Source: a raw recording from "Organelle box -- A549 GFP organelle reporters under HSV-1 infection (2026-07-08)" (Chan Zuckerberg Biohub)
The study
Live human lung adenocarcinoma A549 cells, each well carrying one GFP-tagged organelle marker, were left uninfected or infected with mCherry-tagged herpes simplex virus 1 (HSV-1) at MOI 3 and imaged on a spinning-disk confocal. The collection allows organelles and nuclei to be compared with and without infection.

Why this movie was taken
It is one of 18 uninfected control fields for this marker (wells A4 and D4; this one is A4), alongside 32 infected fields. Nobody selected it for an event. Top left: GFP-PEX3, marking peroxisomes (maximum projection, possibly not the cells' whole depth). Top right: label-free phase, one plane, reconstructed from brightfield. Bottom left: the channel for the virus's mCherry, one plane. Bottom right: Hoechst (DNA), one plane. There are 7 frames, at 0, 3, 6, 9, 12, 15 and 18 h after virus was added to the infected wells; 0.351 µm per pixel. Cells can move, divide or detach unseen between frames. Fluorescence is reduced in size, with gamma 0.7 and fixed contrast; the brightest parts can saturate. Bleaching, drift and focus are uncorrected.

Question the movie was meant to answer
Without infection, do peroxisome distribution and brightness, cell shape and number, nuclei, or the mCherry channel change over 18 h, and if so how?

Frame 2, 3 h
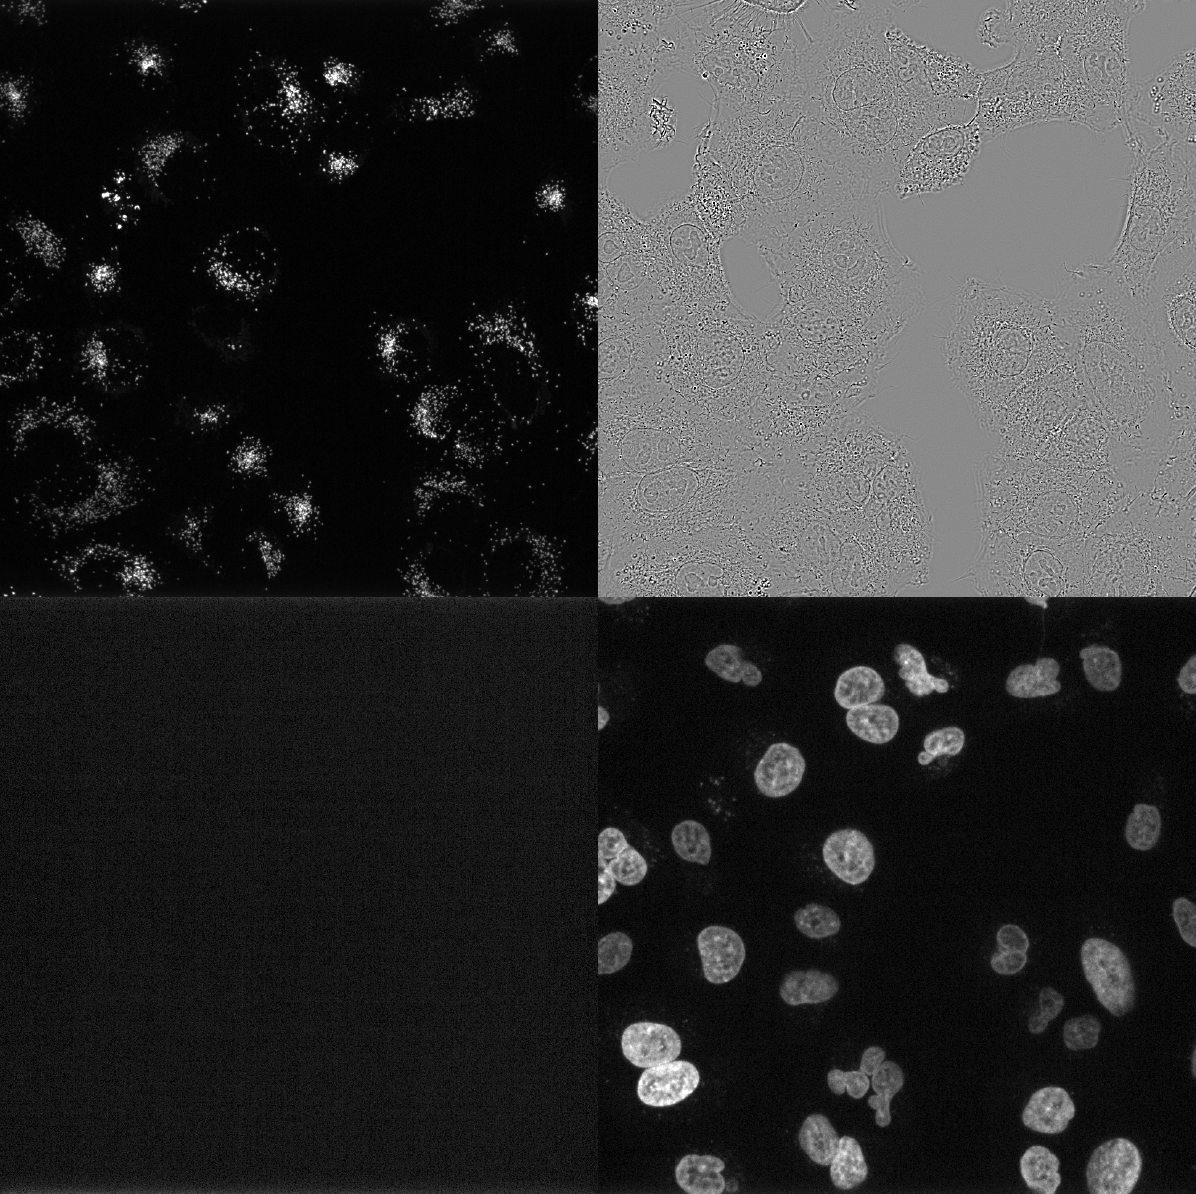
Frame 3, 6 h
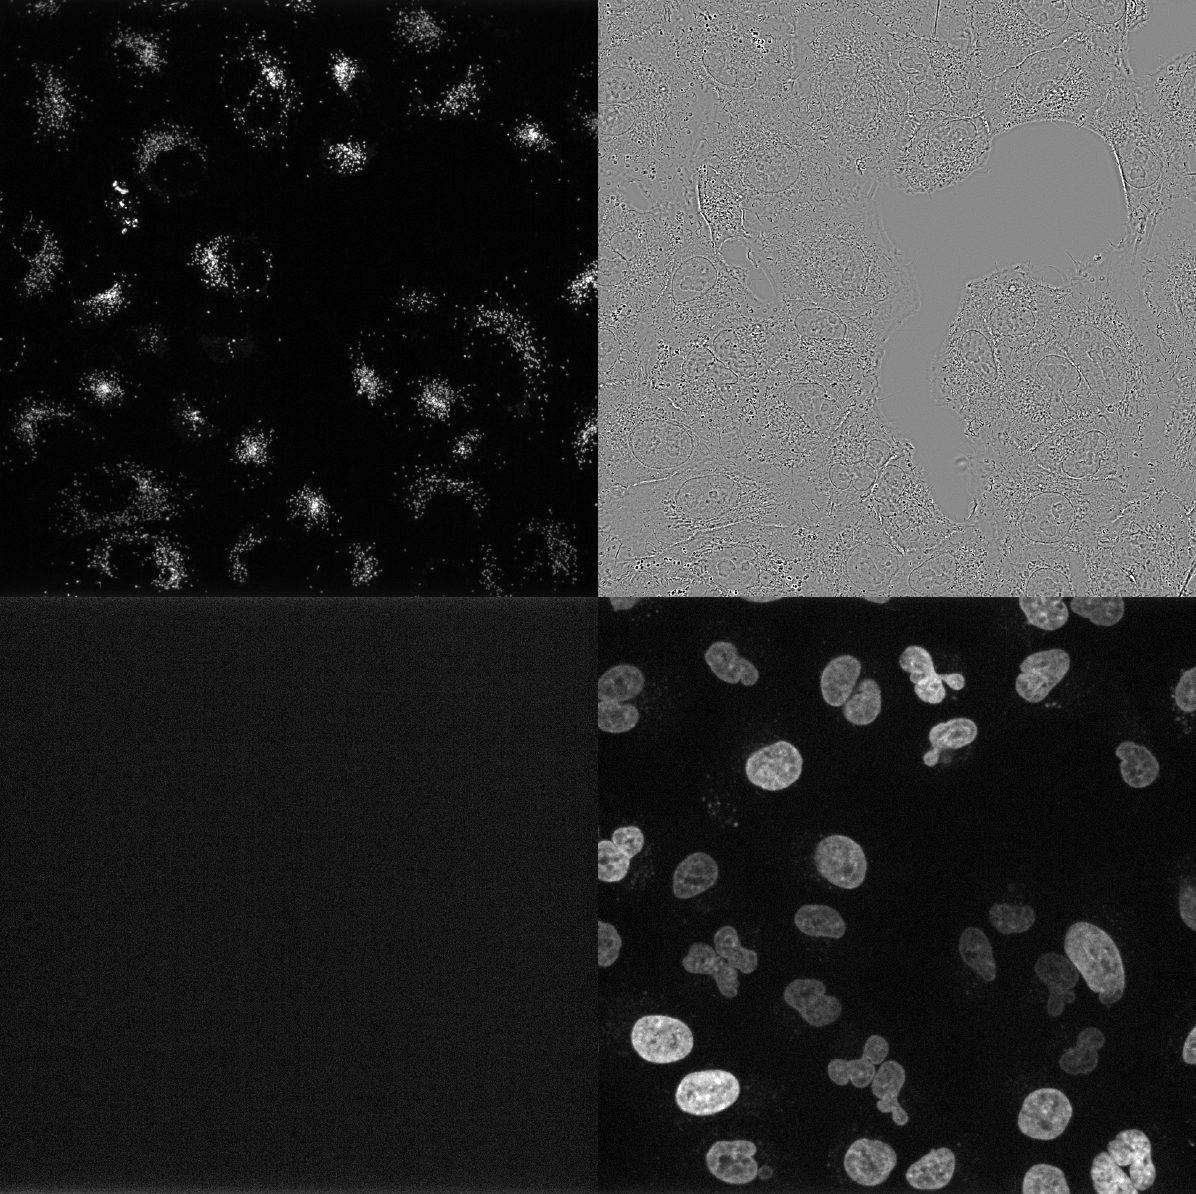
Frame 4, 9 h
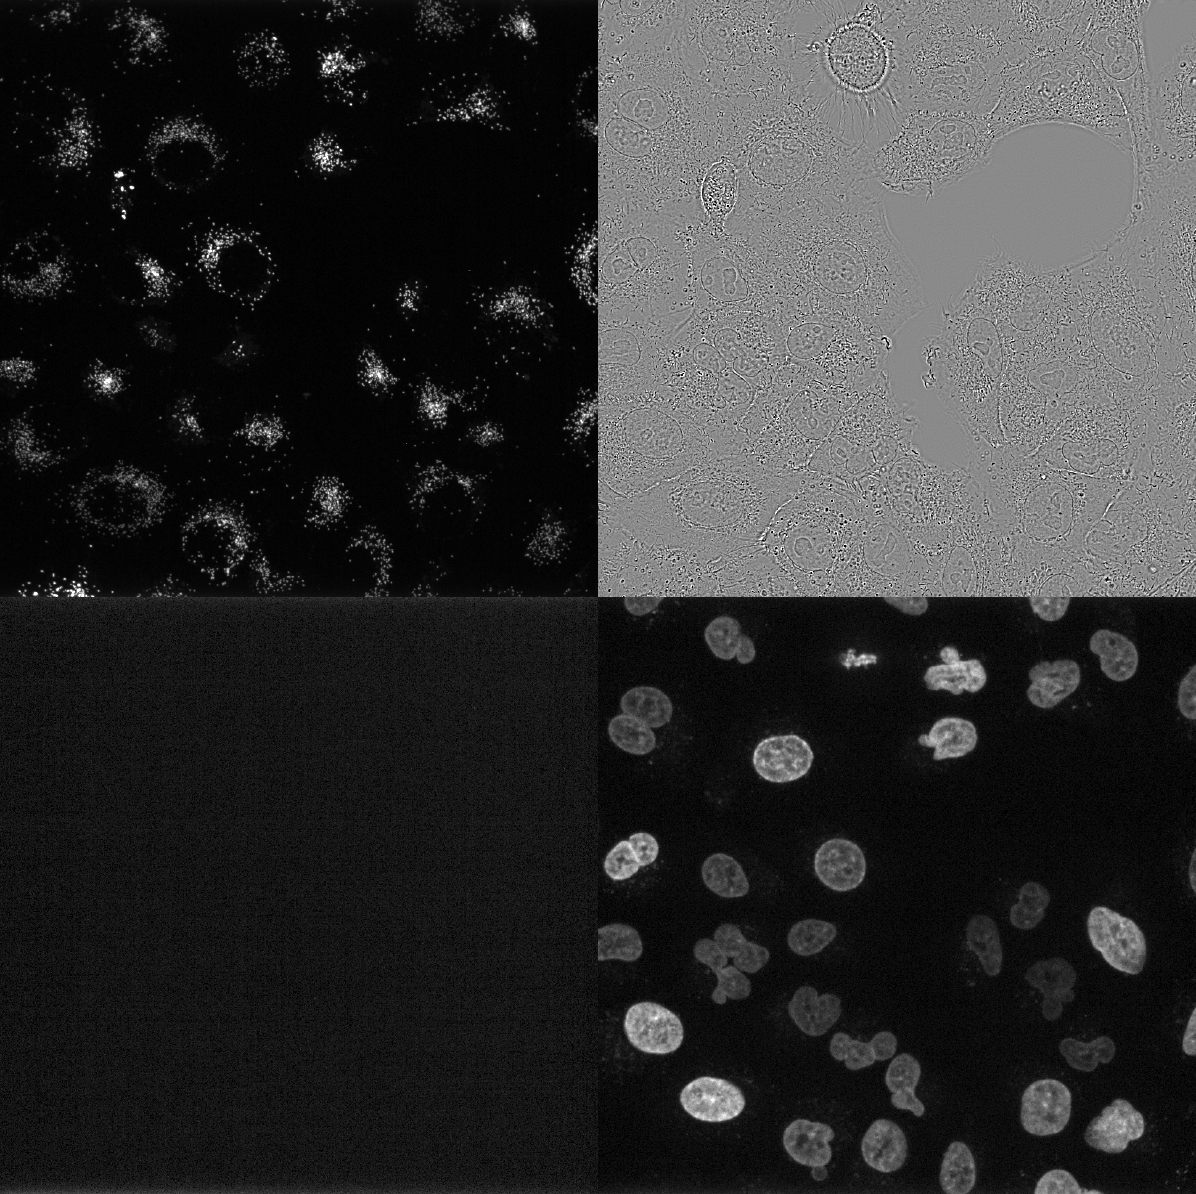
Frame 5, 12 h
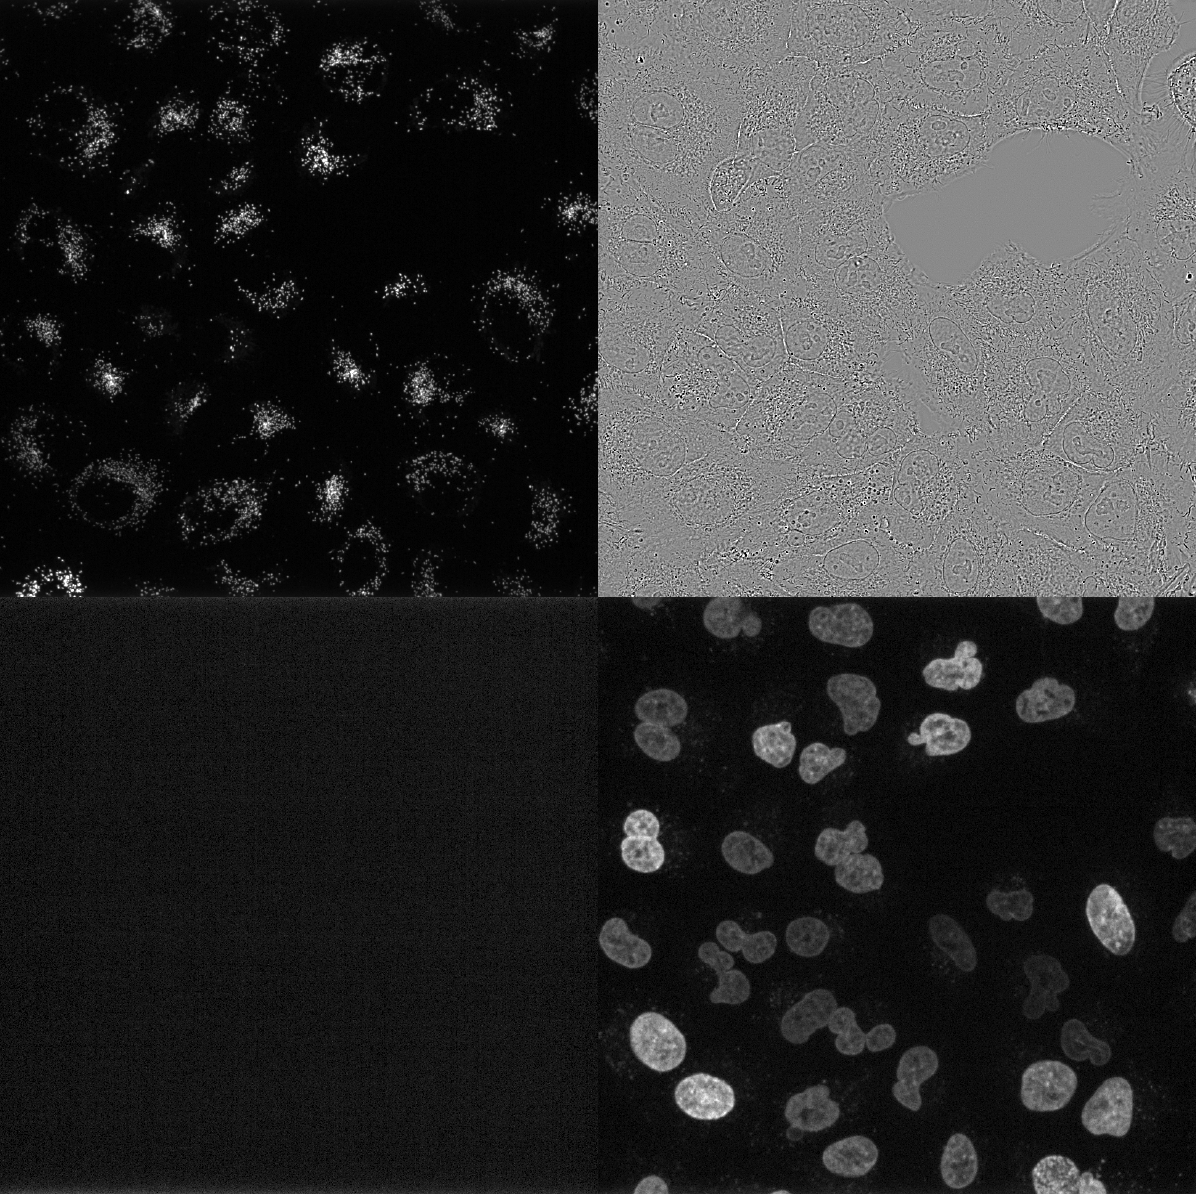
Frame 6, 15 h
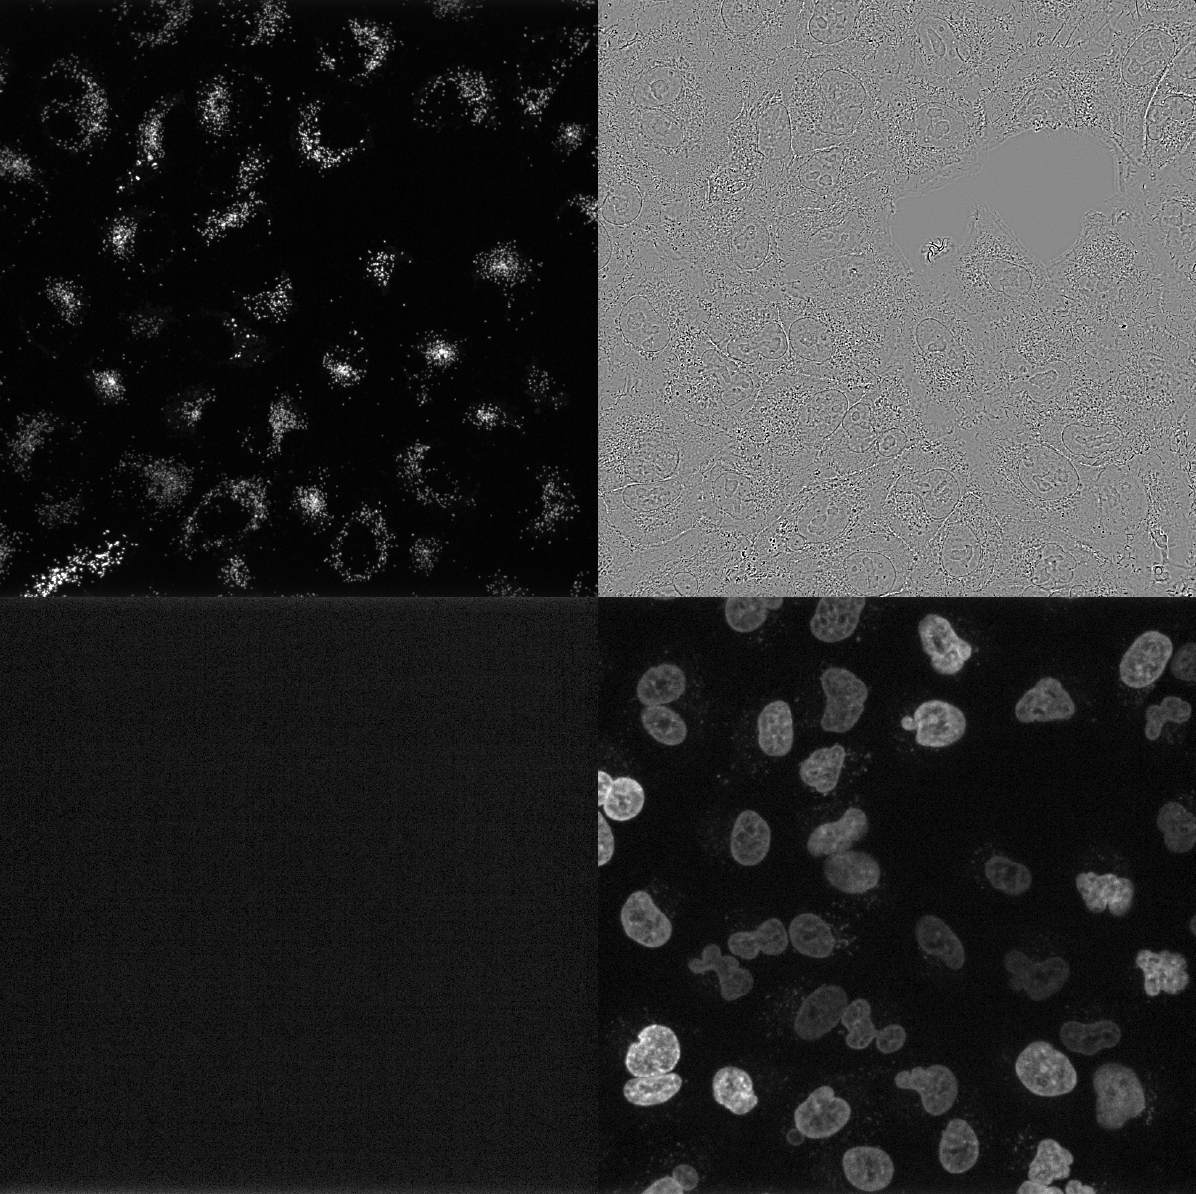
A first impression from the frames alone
A probable binucleate cell pools both genomes into one mitosis and yields two large nuclei. Seen: two abutting nuclei persist from 0 to 6 h with shared peroxisomes. At 9 h one rounded cell holds a single irregular chromosome mass with scattered peroxisomes, and by 12 h two large nuclei lie there, each with peroxisomes. Inference: clustering of extra centrosomes may have produced a pseudo-bipolar division, turning a binucleate cell into two near-doubled mononucleate cells. The field also holds another probable binucleate cell, so this could be a recurrent source of large nuclei.

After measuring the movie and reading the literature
Two-nucleus cell probably divides into two one-nucleus cells
In one example from an untreated lung cancer culture, a cell that probably held two nuclei seems to have put its chromosomes onto one plate and split into two cells with one large nucleus each, a known route for cells with extra chromosome sets, though no test here showed the cell's outline or its DNA amount.

Three decisive tests could not be run: no membrane label shows whether the pair was one cell, no measure gives its DNA content, and no marker shows its centrosomes. What follows is one event in one of six movies.

For the first 6 h, two nuclei sit pressed together near the top of this uninfected field, beside one cluster of peroxisomes and with no membrane line that I can see between them. A gap is measurable at 6 h, not at 0 or 3 h. At 9 h both are gone. One rounded cell, its retraction fibres spread over the pair's former area, holds a bar of chromatin shaped like a metaphase plate seen from the side.

At 12 h two nuclei of 291 and 288 µm² straddle the plate's position, 27.5 µm apart, on an axis 10° from the expected spindle direction. They are unusually alike: 0.4% of 253 random pairs match as well in area and brightness (with thresholds chosen after seeing the case). A one-nucleus cell dividing beside them gave 213 and 181 µm².

I put division of one binucleate cell into these two nuclei at about 75%. Several measurements weaken it. The Hoechst totals agree (698 and 670), but 28.5% of random pairs would agree within a realistic 25% error, and the pair's own total fell from 1161 to 698 before division. PEX3 totals agree (318 and 290) but dip to 102 at 9 h, probably because the maximum projection misses part of a tall cell. Matching that ignores divisions links the upper 12 h nucleus to a neighbour at the top edge, a 24.8 µm move that is rare but possible. A second, separate cell that left unseen is also open: another abutting pair here simply separated.

Single-plane Hoechst and the 3 h gaps hide the steps between, and the projection distorts PEX3. They could mislead about sisterhood and amounts, but could not by themselves create a rounded cell with a plate seen in three channels.

Doubled DNA is not shown: the plate is the largest of five by area but second in length, and the rounded cell does not stand out. Centrosome clustering is untested. Recurrence is unsupported: no comparable event was recognised by eye in five other movies.

The record has no paper. The nearest work opened, PMC5355243, filmed binucleated human bronchial and mesothelial cells dividing bipolarly into near-tetraploid one-nucleus daughters; PMC3208627, PMC11287020 and PMC7250578 agree for drug-made binucleate cells. Only an apparently spontaneous A549 example is left as new.

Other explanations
1. The upper 12 h nucleus is the neighbour seen at the top edge at 9 h (about 0.15). For: matching that does not allow divisions makes this link at 24.8 µm; moves of at least 25 µm are not unknown (0-2 of 31-33 links at 9-12 h, 1-3 of 31-33 at 6-9 h, though the longest may be false links); that neighbour is not otherwise identified at 12 h. The required dimming (0.82) is within range (14% of 22 nuclei as low). Against: the edge nucleus needs only a short move to leave the field, median displacement is 5.0-6.9 µm, the lower nucleus would lack a sister, and the two 12 h nuclei are unusually alike and straddle the plate. Even if true, the pair could still have been one binucleate cell.
2. Two separate abutting cells, one dividing and the other leaving (about 0.1). For: no membrane label; another bright abutting pair in this field separates at 6 h. Against: no nearby nucleus at 9 h is left over except the edge one, which has a sliver at 6 h, and one cell's fibres cover the former site.
3. One deeply cleft nucleus (under 0.03). Against: clear gap at 6 h.
4. Focus, drift, projection or splice artefact as sole cause: excluded by the agreement of Hoechst, phase and PEX3 with continuous neighbours.

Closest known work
Nearest: PMC5355243 (opened, passages): live imaging of human bronchial epithelial and mesothelial cells; binucleated cells divide bipolarly, and daughters tested by FISH include near-tetraploid mononucleated cells. Same: binucleate to bipolar to mononucleate. Differs: asbestos or cytochalasin, many cells, ploidy measured; untreated divisions gave 0.92% and 7.19% binucleation. Left as new: only one apparently spontaneous example in A549.
PMC3208627 (opened, passages): 86-91% of cytochalasin-made binucleate HCT116, H1299 and HeLa cells enter mitosis; bipolar and multipolar examples, centrosome clustering stained. Differs: drug-made, not A549.
PMC11287020 (opened, passages): bipolar mitosis after genome doubling varies from about 10% (HeLa) to 80% (RPE1). Keyword search gave no passage on A549; not proof of absence from its figures.
PMC7250578 (opened, passages): about 20-30% of newly tetraploid DLD-1/RPE-1 cells have bipolar anaphase; centrin live imaging shows clustering.
PMC554097 (opened, passages): no tetraploidy checkpoint in binucleate fibroblasts.
PMC6721694 (not opened; abstract only): fates of heat-induced polyploid cancer cells.

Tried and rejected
Hoechst as a DNA measure: too variable between focal planes and cells, and the 698-to-670 match is not discriminating. Ring fits for rounded-cell size: several visibly wrong. Daughter areas in other movies: most picks missed, merged or caught unfinished nuclei, so the size comparison rests on one division in the same field. PEX3 Voronoi totals: contaminated by bright debris beside the comparison cell; fixed circles used instead. Nearest-neighbour displacement (maximum 12.2 µm) was biased towards short moves; one-to-one matching allowing long moves replaced it and weakened the case. Recurrence: one suspected binucleate pair in the field separated and another stayed abutting without dividing. A549-specific reports: none found in titles and abstracts.

